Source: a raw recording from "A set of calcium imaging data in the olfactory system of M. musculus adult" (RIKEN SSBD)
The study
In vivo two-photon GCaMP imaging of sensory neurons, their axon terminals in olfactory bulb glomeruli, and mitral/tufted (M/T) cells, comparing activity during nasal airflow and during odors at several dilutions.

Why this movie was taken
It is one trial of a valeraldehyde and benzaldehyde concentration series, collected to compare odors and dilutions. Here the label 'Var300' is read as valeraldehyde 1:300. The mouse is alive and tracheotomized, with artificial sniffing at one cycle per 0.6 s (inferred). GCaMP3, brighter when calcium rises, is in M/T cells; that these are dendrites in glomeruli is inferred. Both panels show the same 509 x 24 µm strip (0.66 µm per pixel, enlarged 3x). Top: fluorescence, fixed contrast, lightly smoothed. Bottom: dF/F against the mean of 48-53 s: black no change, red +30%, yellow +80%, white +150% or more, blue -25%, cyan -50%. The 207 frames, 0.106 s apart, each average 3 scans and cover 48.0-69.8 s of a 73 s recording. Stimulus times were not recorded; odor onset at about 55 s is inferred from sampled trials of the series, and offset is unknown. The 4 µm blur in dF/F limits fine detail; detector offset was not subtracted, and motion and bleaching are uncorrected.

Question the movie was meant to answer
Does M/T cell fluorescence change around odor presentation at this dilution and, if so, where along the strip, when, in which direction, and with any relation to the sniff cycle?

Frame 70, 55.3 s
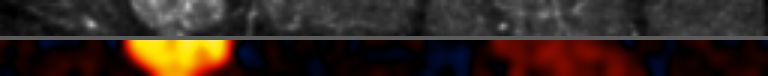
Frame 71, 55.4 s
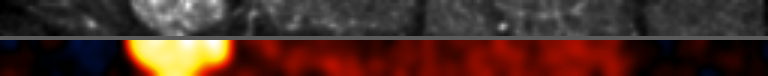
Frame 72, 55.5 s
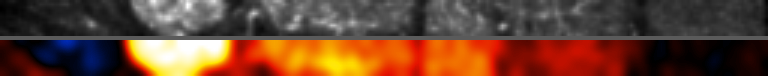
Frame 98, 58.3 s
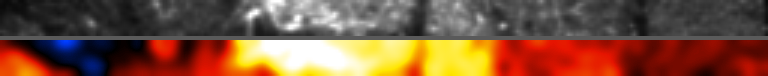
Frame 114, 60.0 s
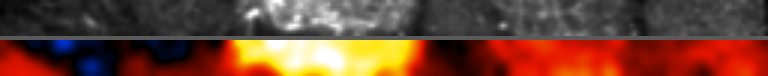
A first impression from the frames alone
One glomerular tuft responds twice: burst, several seconds of silence, then a return that grows sniff by sniff. Seen: the tuft rises from 55.2 s, peaks near 55.8 s at about 170%, is near baseline by about 59-60 s, stays there until about 64 s, then returns with sniff peaks of roughly 10, 27, 50 and 65%, up to about 83% at 69.5 s. From the notes: the 1:8100 trial shows a sustained response with no return. Established: strong odor can drive sensory neurons into depolarization block or adaptation. Inference: the tuft may fall silent because its receptor neurons are overdriven, then resume as odor washes out and concentration falls back through their working range. This would explain why it grows while the central tuft wanes. An off response, rebound or second odor exposure would look similar.

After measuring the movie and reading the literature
Silenced glomerulus returns after strong odor has ended
In one trial in one mouse, a smell-processing unit gave a two-second burst to a strong odor, went silent while the odor was probably still on, and came back about three seconds after it seems to have ended, with a sniff timing unlike its response to a weak dose of the same odor.

The causes cannot be tested here: there is no odor or flow log, no receptor-terminal imaging and no repeat of this dose. What follows is one trial in one mouse.

A glomerular tuft of mitral/tufted dendrites answered strong valeraldehyde with a burst, fell silent and came back. This is real, in 1 of 5 movies. Its signal halves by 57.2 s, is at baseline from 59.5 to about 63.5 s and has clearly returned by 64.5 s; sniff peaks climb for four sniffs and then nearly level off. The return stays inside the tuft's borders while its neighbour fades, and motion is below a native pixel. Frame averaging and cropping would not make this; display stretching affects amplitudes, not timing.

Several signals in other trials fall near 61.5 s. If that is odor offset, the silence begins with odor on and the return follows offset by 3 s. This tuft shuts off earlier at higher dose in 2 of 2 odors. A second tuft shows the burst, silence and weak return in the same movie, but its half-fall is not clearly dose-dependent (58.3 versus 58.7 s).

Sniff timing also differs. The tuft peaks 345 ms after a flow-locked strip during the return, but at 5 ms during valeraldehyde 1:8100, in a 598 ms cycle. That compares two trials; its phase in the 1:300 burst could not be measured. Within trials, the second tuft shifts by a third to nearly half a cycle after offset in 4 of 4 movies that have a rhythm there. Other units weaken a common rule: the central tuft sits near 320 ms even before odor and drifts before offset, the rightmost unit is already near its final phase, and a fourth unit stays at 400-480 ms.

Odor left in mucosa or tubing is the best guess for the return. Lasting, sniff-modulated activity in the insensitive central tuft agrees, but persistent firing with flow-timed inhibition, or a dose-dependent phase, could look alike.

The overdrive idea is half supported. Spike truncation by strong odor is proposed for receptor axons, but after benzaldehyde 1:900 the silenced tuft did not return, against simple passage back through a working range. The same trial weakens release from central-tuft inhibition. Receptor block, adaptation and bulbar inhibition cannot be told apart.

Nearest opened work, PMC11908152, reports sensitive mitral/tufted glomeruli losing output at high dose; the return and its timing are what remains. The source paper, whose Fig. 6/S6 probably plots these trials, was not readable. Decisive test: log odor and flow, image receptor terminals, and stop or reverse flow after offset.

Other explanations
1. Intrinsic off-response, rebound, or flow-timed inhibition of persistent firing: 0.2. For: starts 3 s after inferred offset; could share a phase. Against: no dip below baseline in the silence; slow sniff-by-sniff growth.
2. Lateral inhibition released as T2 wanes: 0.25 as contributor to the silence. For: T2 high in the silence and falling at return. Against: T1 collapses while T2 goes from 288 to 252%; in benzaldehyde 1:900 T1 is silenced with T2 at 40-73% and stays silent after T2 falls below 13%.
3. Second odor delivery near 64 s: 0.04. T2 falls through it and L0 does not rise again; no valve log.
4. Bleed-through, motion, focus: below 0.03.
5. Ordinary receptor or mitral/tufted adaptation without block: not separable from block.
6. Pump change: unlikely; the reference strip keeps its phase to about 40 ms in 5 of 5 movies, but its amplitude halves during odor at 1:300 (13.5 to 6.7%) and its nature is unknown.
7. Phase depends on dose or adaptation state rather than on residual odor: open. Benzaldehyde T1 phase moves with dose (479, 509, 532 ms), and the T1 comparison differs in dose.

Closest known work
Nearest opened: PMC11908152 (passages): mitral/tufted glomeruli in awake mice whose response drops as concentration rises, mostly sensitive ones, explained by inhibition. Same: sensitive units lose output at high dose. Left as new: silence within one odor, later return, changed sniff phase; none in the passages read.
PMC6045664 (opened, passages): receptor axons; strong responses truncated, proposed via sodium channel inactivation. Input side; no return seen.
PMC4672005 (opened, passages): adaptation and dilution change mitral/tufted responses alike; cites Lecoq 2009 on peripheral adaptation at high concentration (PMC6666444, not available).
PMC8474650 (opened, passages): mitral/tufted adaptation across pulses.
PMC8578712 (opened, passages): adaptation of glutamate input over artificial inhalations.
PMC12236928 (opened, passages): late glomeruli suppressed by early ones; here the earliest unit is silenced.
PMC4208450 (opened, passages): odor in reverse nasal flow drives glomeruli; nose flushed between trials.
PMC3761593 (odor afterimage): title only; not available.
PMC5517565, PMC5890244, PMC3027679, PMC8127944, PMC7073388: passages opened, nothing matching. PMC4585128: abstract only.

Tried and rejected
Rejected: repeated frames, saturation, drift, bleed from T2. A second odor pulse is unlikely, not excluded. Registration failed on a code error, replaced by correlation search. Phase fits repeated with common frequency, same-window reference and bootstrap. Withdrawn from my first draft: 'all post-offset signals converge on one phase' (T4 at 1:300 does not; T2 and T5 were already near it) and 'phase flip of T1' as a within-trial result. At 1:8100, T1 sits below baseline after odor (-17 to -22% gray, -9 to -12% colour map), so its pre-odor level may include activity, or drift; unresolved. T2's pre-odor 320 ms rhythm in valeraldehyde trials (4.8-5.9 versus 1.0-2.5 in benzaldehyde) could be carry-over between trials; untested. Inhalation and exhalation cannot be assigned without a flow trace.

